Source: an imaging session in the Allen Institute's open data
# Deep visual cortex answers a familiar image twice, and both answers shrink when the mouse stops

When a picture disappears, the neurons that signal it might be expected to go quiet. In the deep primary visual cortex of this mouse, most did. But twenty excitatory cells were only then getting started. Each became active in the blank interval after a preferred picture, and together they covered all eight pictures in the task.

The mouse had to compare each picture with the one before, so these cells look like a memory that bridges the blank. Yet their activity followed running more than it followed the task. It fell to about a third when the mouse stood still, and it carried on after the mouse had given up, provided it was running. They behave like a visual after-response that locomotion amplifies, much as it amplifies the response to the picture itself.

## The circuit and the experiment

Primary visual cortex receives the retinal image through the thalamus. Its excitatory cells pass signals to other areas, while inhibitory cells and inputs related to movement and arousal regulate how strongly they respond. This recording followed 340 excitatory cells 375 µm below the surface. The Allen Institute uses that depth for layer 5, a main output layer, although the layer was not confirmed here. The cells carried GCaMP6s, a slow calcium indicator imaged 31 times a second. Its detectable events probably favour bursts over single spikes.

A 110-day-old male mouse watched natural images flash for 250 ms, separated by 500 ms of grey. One image repeated until it changed, and a lick after the change earned water. Licking too early postponed the change. The mouse had seen these images in 15 earlier sessions. Today, for the first time, about one flash in twenty-five was left out. Five minutes of grey preceded and followed the hour-long task, and a repeated film ended the session.

For the first 42 minutes the mouse worked well, despite many early licks. It caught 138 of 152 changes, typically licking after 0.4 s, and licked at 4 of 22 sham changes. Thirteen of its 14 misses were changes to the same picture. It ran 82% of the time. In the last 12 minutes it had quit, catching 3 of 67 changes, but it still ran often. Numbers below come from the working period unless stated otherwise.

## Two groups of cells take turns

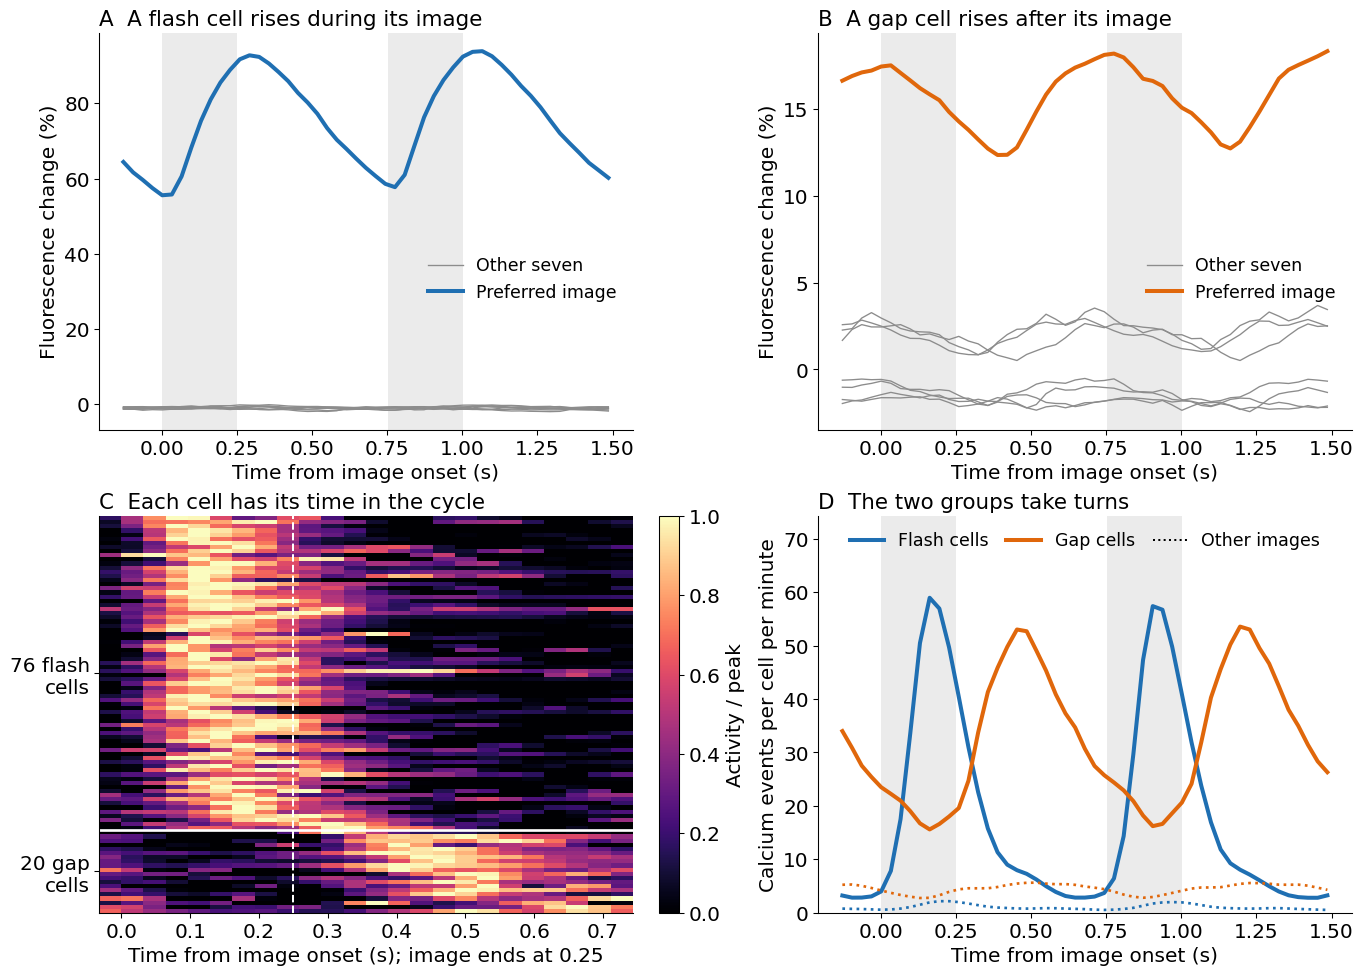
A third of the cells, 114, had a clear image preference: their best image raised fluorescence at least 5% above a typical image. Of these, 76 rose while the image was on the screen, and I call them flash cells. Twenty dipped during the image and rose during the grey, and I call them gap cells. The other 18 had no clear phase, so the two groups may be ends of a continuum. Panels A and B show one cell of each kind, with the images shaded. Fluorescence stays raised throughout because the indicator outlasts each cycle.

Flash cells reached half their peak activity about 60 ms after image onset, most between 30 and 120 ms. Gap cells did so at about 370 ms, some 120 ms after the image had gone, most between 300 and 560 ms. The order within each group was moderately repeatable across separate trials, with rank correlations near 0.55. Panel C orders the cells on half the trials and shows the other half.

Gap cells cared which image had just ended. They averaged 42 events per minute in the grey after their preferred image and 5 after the others (panel D). Two very active cells lift these averages, but the median cell showed an elevenfold difference. Every image had at least one gap cell, and the cells were scattered across the field.

The population therefore still reported the image just before the next one arrived. Events in the last quarter second of grey identified it on 47% of held-out trials, against 12.5% by chance. The 20 gap cells alone reached 39%, or 23% without the two most active, and the 76 flash cells only 23%. Running, eye and brain movements together reached 24%, so behaviour carried some image information too, but considerably less than the population.

Gap timing held in 41 of 42 cases when cells were picked on half the trials and checked on the rest. Nor was it created by subtracting the glow of surrounding tissue: 16 of the 20 cells showed image-specific activity in the grey without that subtraction.

Late responses are known from other work. Funayama and colleagues (2015, PLoS Biology) found an orientation-selective depolarisation in upper-layer cells from about 0.4 s after a brief grating. The gap cells may be a deep-layer relative. One likely mechanism is rebound, in which a particular image inhibits the cell and its removal releases it. Another is ordinary vision: when a dark patch returns to grey, that spot brightens and drives cells that prefer light. The session cannot separate these, and neither requires a memory circuit.

## Running strengthens the gap response

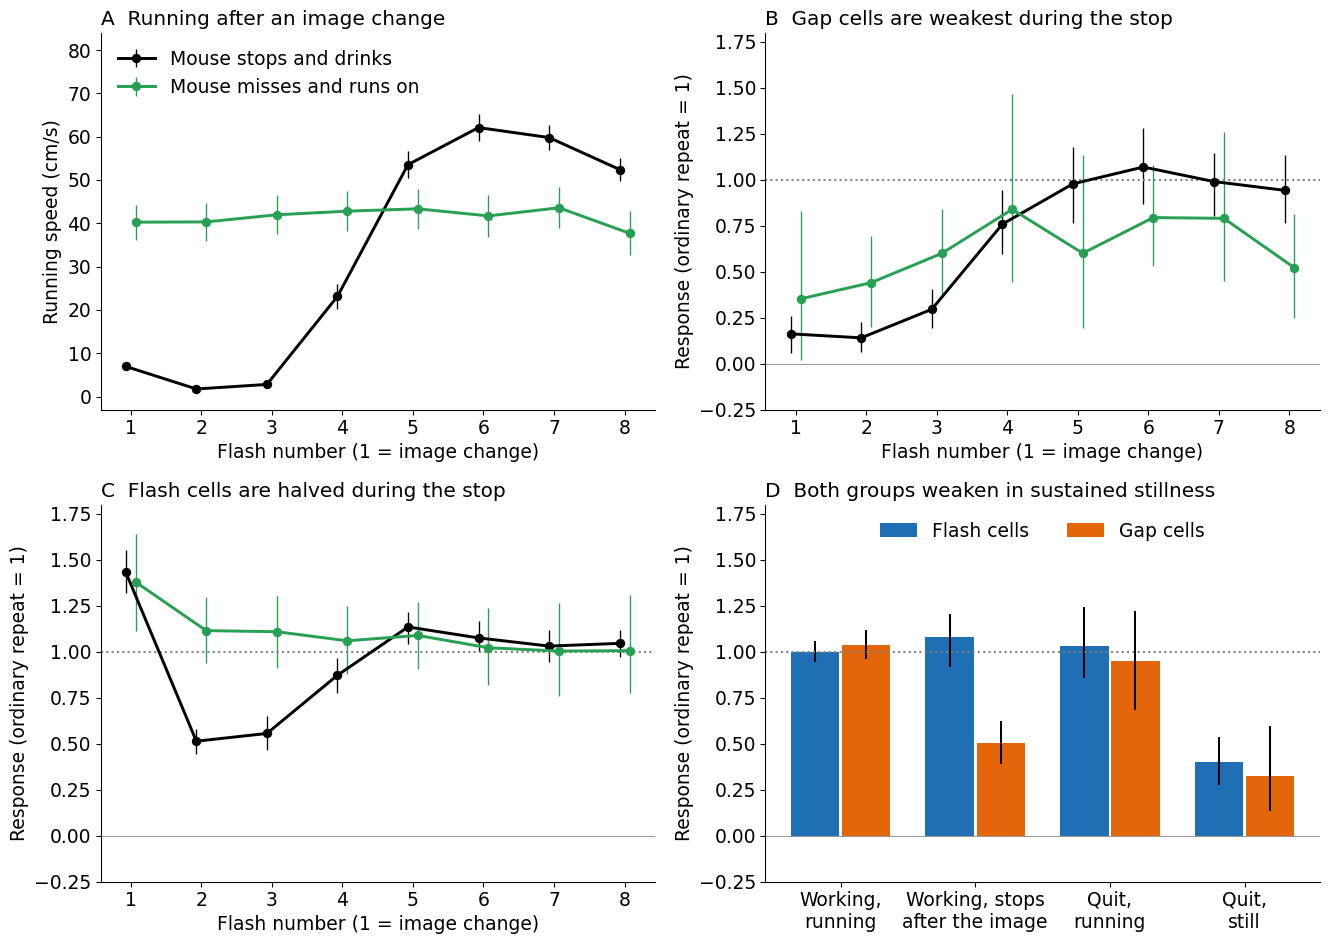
In this figure and below, a response is the calcium a cell adds for its preferred image, beyond what it adds for other images. An ordinary repeat, the fifth flash or later, is set to 1. Error bars are 95% intervals.

After each detected change the mouse stopped for about two seconds to drink. Gap cells gave little through this stop, averaging 0.22 after the second and third flashes. They reached 0.76 on the fourth, as the mouse set off again, and 0.98 on the fifth (panels A and B).

The stop explains only part of this slow start. The mouse ran on through 45 missed changes, 35 of them after the working period. Gap cells then gave 0.52 after the second and third flashes, more than twice their response during drinking. But they still built up, from an uncertain 0.35 after the first flash to an average of 0.88 from the fifth onward.

Stopping weakened them without any reward, too, and within a single cycle (panel D). While the mouse worked, their response was 1.04 during running and 0.51 when it halted just after an image, nearly always to lick too early. After it quit, the response was 0.95 during running and 0.32 during stillness. A few cells lift these late averages: the median cell gave 0.38 and 0.11. Across the whole task, 18 of the 20 cells were weaker when the mouse was slow or still.

Running was not enough by itself. With the mouse running in front of a steady grey screen, gap cells gave only two or three events per minute. They responded fully at constant speed, so they were not just reporting acceleration between flashes. The running effect also survived allowance for pupil size, gaze, licking and brain movement. These cells respond best to the right image in a moving animal, although finding them in a mouse that mostly ran favours such cells.

A candidate mechanism involves VIP interneurons, which inhibit other inhibitory cells and can thereby release excitatory ones. In the upper layers they are more active during running. With familiar images in this task, they ramp up during the grey and are suppressed by each flash (Garrett and colleagues, 2020, eLife). An image-specific after-response could cross threshold more easily when that release coincides with it. This is a guess. No interneurons were recorded here, and during visual stimulation running also excites the interneurons that VIP cells are supposed to silence (Pakan and colleagues, 2016, eLife).

## Stopping halves the response to the image itself

Flash cells were also turned down after a reward (panel C above). They answered the change at 1.43, fell to 0.53 on the next two flashes, and recovered to 1.14 by the fifth. The dip appeared in 70 of the 76 cells.

A fall after the first flash would usually be called adaptation. Yet the same second and third flashes evoked 1.11 when the mouse missed the change and kept running. Within the working period, the often-missed picture showed the same contrast: 1.19 after misses and 0.63 after rewards. Most of the fall therefore depends on what the animal does next. The eye stayed open during drinking, and the pupil narrowed by only about 3%.

Flash cells did not need a reward to weaken. After the mouse quit, they gave 1.03 during running and 0.40 during stillness, a loss not clearly smaller than that of the gap cells. The eyelids had narrowed by then, but unrewarded still moments with the eye open, taken from the whole task, gave a similar 0.47. The brief halts during work spared flash cells, at 1.08, presumably because the image had arrived while the mouse was still running.

Running is known to raise the gain of visual responses in this cortex, as Pakan and colleagues also found. Losing that gain is the simplest explanation for the dip in both groups. Drinking may add to it, since the few longer pauses during work did not clearly lower flash cells (0.97, with an interval of 0.6 to 1.3).

## Repetition costs flash cells little

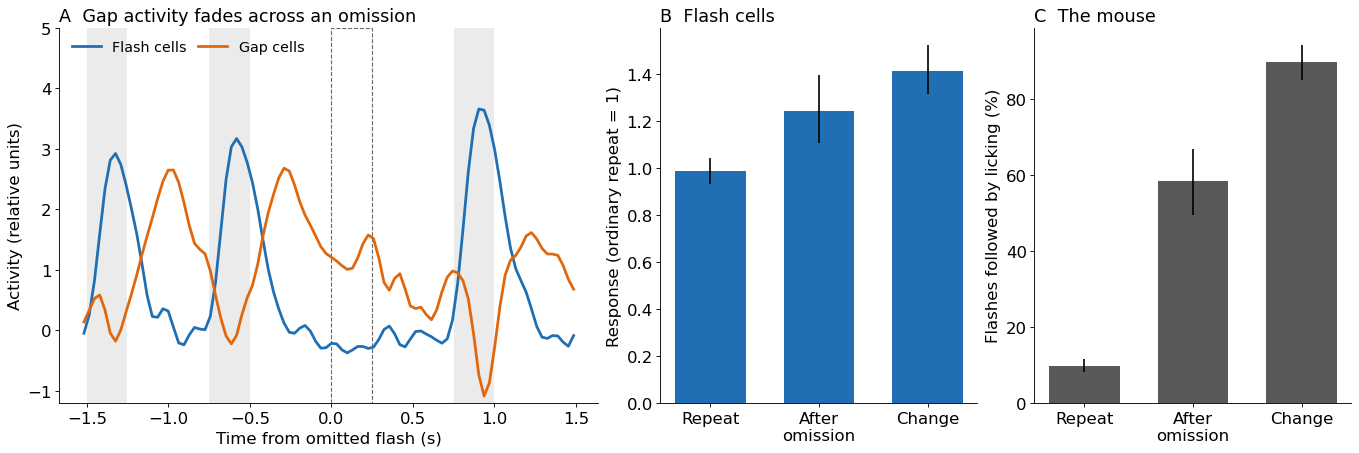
A changed image drove flash cells about 1.4 times as strongly as an ordinary repeat (panel B). The ratio lay between 1.3 and 1.6 under different assumptions about the indicator's decay, and was about 1.9 for discrete events, which favour large responses. Cells differed widely: 20 of the 76 more than doubled their response at a change, while 24 responded less than to a repeat. Flash cells were picked for answering repeats, and cells picked for answering changes gave a ratio nearer 1.6. Another 17 cells responded to changes without qualifying as tuned during repeats.

After the first few flashes, there was little further loss. During running, the response was 1.05 on flashes five to eight and 0.96 from the sixteenth onward. These cells went on reporting their image for as long as it kept returning.

There was a hint of longer history. An image last seen under 30 s earlier evoked a change response about 23% smaller than the same image after more than two minutes away (p = 0.002 for the trend). This did not recur among 55 later changes, so it remains tentative.

Synapses that weaken with use and recover with rest could produce both effects. Hu and colleagues (2021, PLoS Computational Biology) proposed such depression as the memory for this task, drawing on upper-layer recordings. Only one picture was missed often enough to compare the extra response with the decision. The mouse missed 13 of 20 changes to it, yet its flash cells responded about as strongly on misses, 1.65, as on rewarded changes, 1.73. Whatever made that picture hard, it was not a weak change signal in these cells.

## The first omissions fool the mouse

When a flash was left out, flash cells did not fill in the missing image. Gap-cell activity faded through the long blank, reaching a third of its usual level about a second after the last image ended (panel A above). By the end of the blank the population's events identified the image on only 18% of trials, close to chance.

A small set of 14 cells, 4% of the population, rose gradually through omissions, and none did so at control times. Two brightened by about 11%, and the rest by only 1 to 3%, visible once the surrounding glow was subtracted. Four were also gap cells. Their rise may be activity that the next flash normally cuts short, and it need not signal surprise.

The mouse almost never licked during the omission itself, doing so on 2% of occasions. But when the same image came back, it licked on 65 of 111 occasions, or 59%. That compares with 10% for ordinary repeats and 90% for real changes (panel C). It made this mistake on 23 of the first 30 occasions and on about half of the rest. One extra cycle of grey was apparently enough to make an unchanged image pass for a new one.

Flash cells were likewise intermediate, answering the returning image at 1.24. Hu and colleagues reported the same kind of error, and their depressing-synapse model reproduces it, because synapses recover during the longer blank. The match here holds only on average. Flash cells did not respond reliably more on the occasions when the mouse licked, and their discrete events showed almost no boost. The fading gap signal would also fit the error, but on ordinary trials its strength did not predict the next flash response (correlation 0.02).

## A few cells carry the task while most stay quiet

During work, the median cell produced about one detectable event every two minutes. Nine cells supplied half of all event activity, summed by size. An ordinary flash evoked events in only three or four of the 340 cells. Some of this quiet probably reflects what could be detected, since the typical cell in the brightest third of the field gave seven times as many events as one in the dimmest third. Large calcium transients, those above 25% of resting fluorescence, typically rose by 43% and lasted 1.3 s. One in a hundred approached or exceeded 300%.

Tuning was narrow. Of the 76 flash cells, 57 gave more than half their best response to just one image. The median flash cell stood clearly above its background on only 36% of preferred flashes, though 12 did so on more than 80%. Even so, the whole population's graded signals identified the current image on 99% of held-out flashes. Selective input combined with strong inhibition is the usual explanation for such a sparse but accurate code. Familiarity may add to it, since Garrett and colleagues found less activity for familiar images than for novel ones.

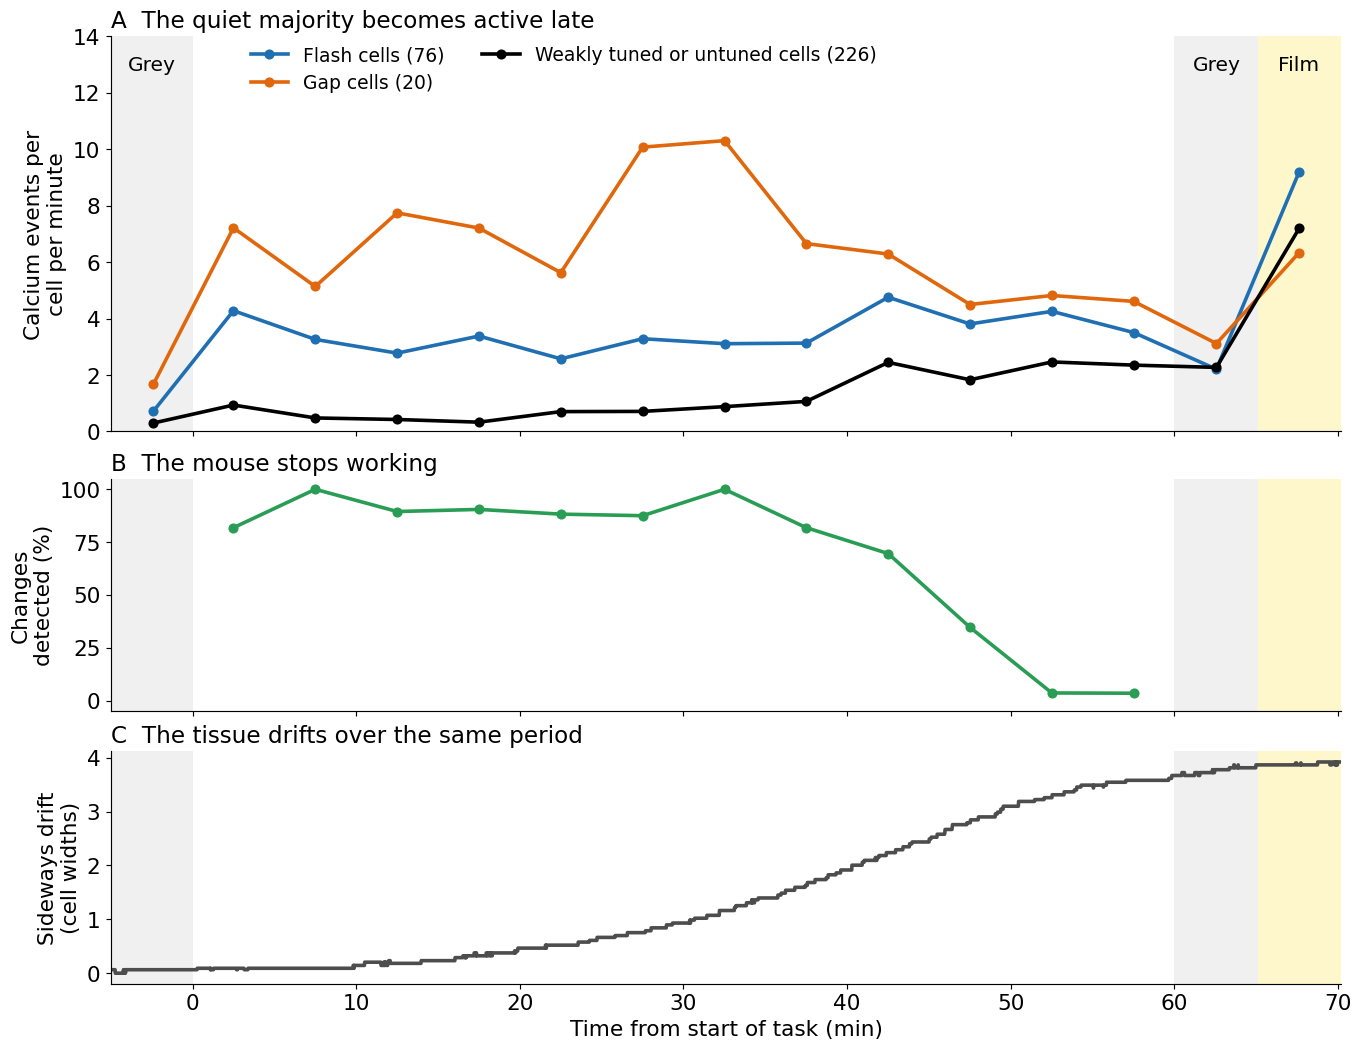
The 226 cells without strong image preferences were capable of much more. They averaged 0.6 events per minute in the first half hour, 2.3 after the mouse quit, and 7.2 during the film. Ninety-nine of them had a film response above 10% that recurred on held-out repeats. The threefold jump from the preceding grey screen came with almost no movement of the tissue. Eight still pictures probably just miss the features that most of these cells prefer.

The earlier rise, as the mouse lost interest, is harder to read. It appeared during running and on the grey screen as well, which would fit a loosening of inhibition when the task ends. But over the session the tissue slid sideways by about four cell widths, and much of that happened during the same minutes (panel C). Any accompanying change of depth could have brought quiet cells into better focus. The visible eye also shrank by a quarter. Three quarters of flash cells and gap cells kept their preferred image late in the session, so those groups remained recognisable, but the general increase cannot be credited to motivation.

## What the session adds up to

In this one field in one mouse, a small set of deep excitatory cells reported each familiar image while it was visible, and a second set reported it after it had gone. The first signal adapted modestly and was halved when the mouse stood still. The second lasted about a second, grew with repetition, and fell to about a third in stillness. Both are easy to misread when aligned only to image changes, because a successful mouse stops to drink just then. The stop exaggerates both the adaptation of flash cells and the build-up of gap cells.

Whether other brain areas use the gap signal is unknown. It persisted without task performance, but it was also present throughout the running with which this mouse did the task. Silencing the cortex only during the grey intervals would test whether the mouse needs it.

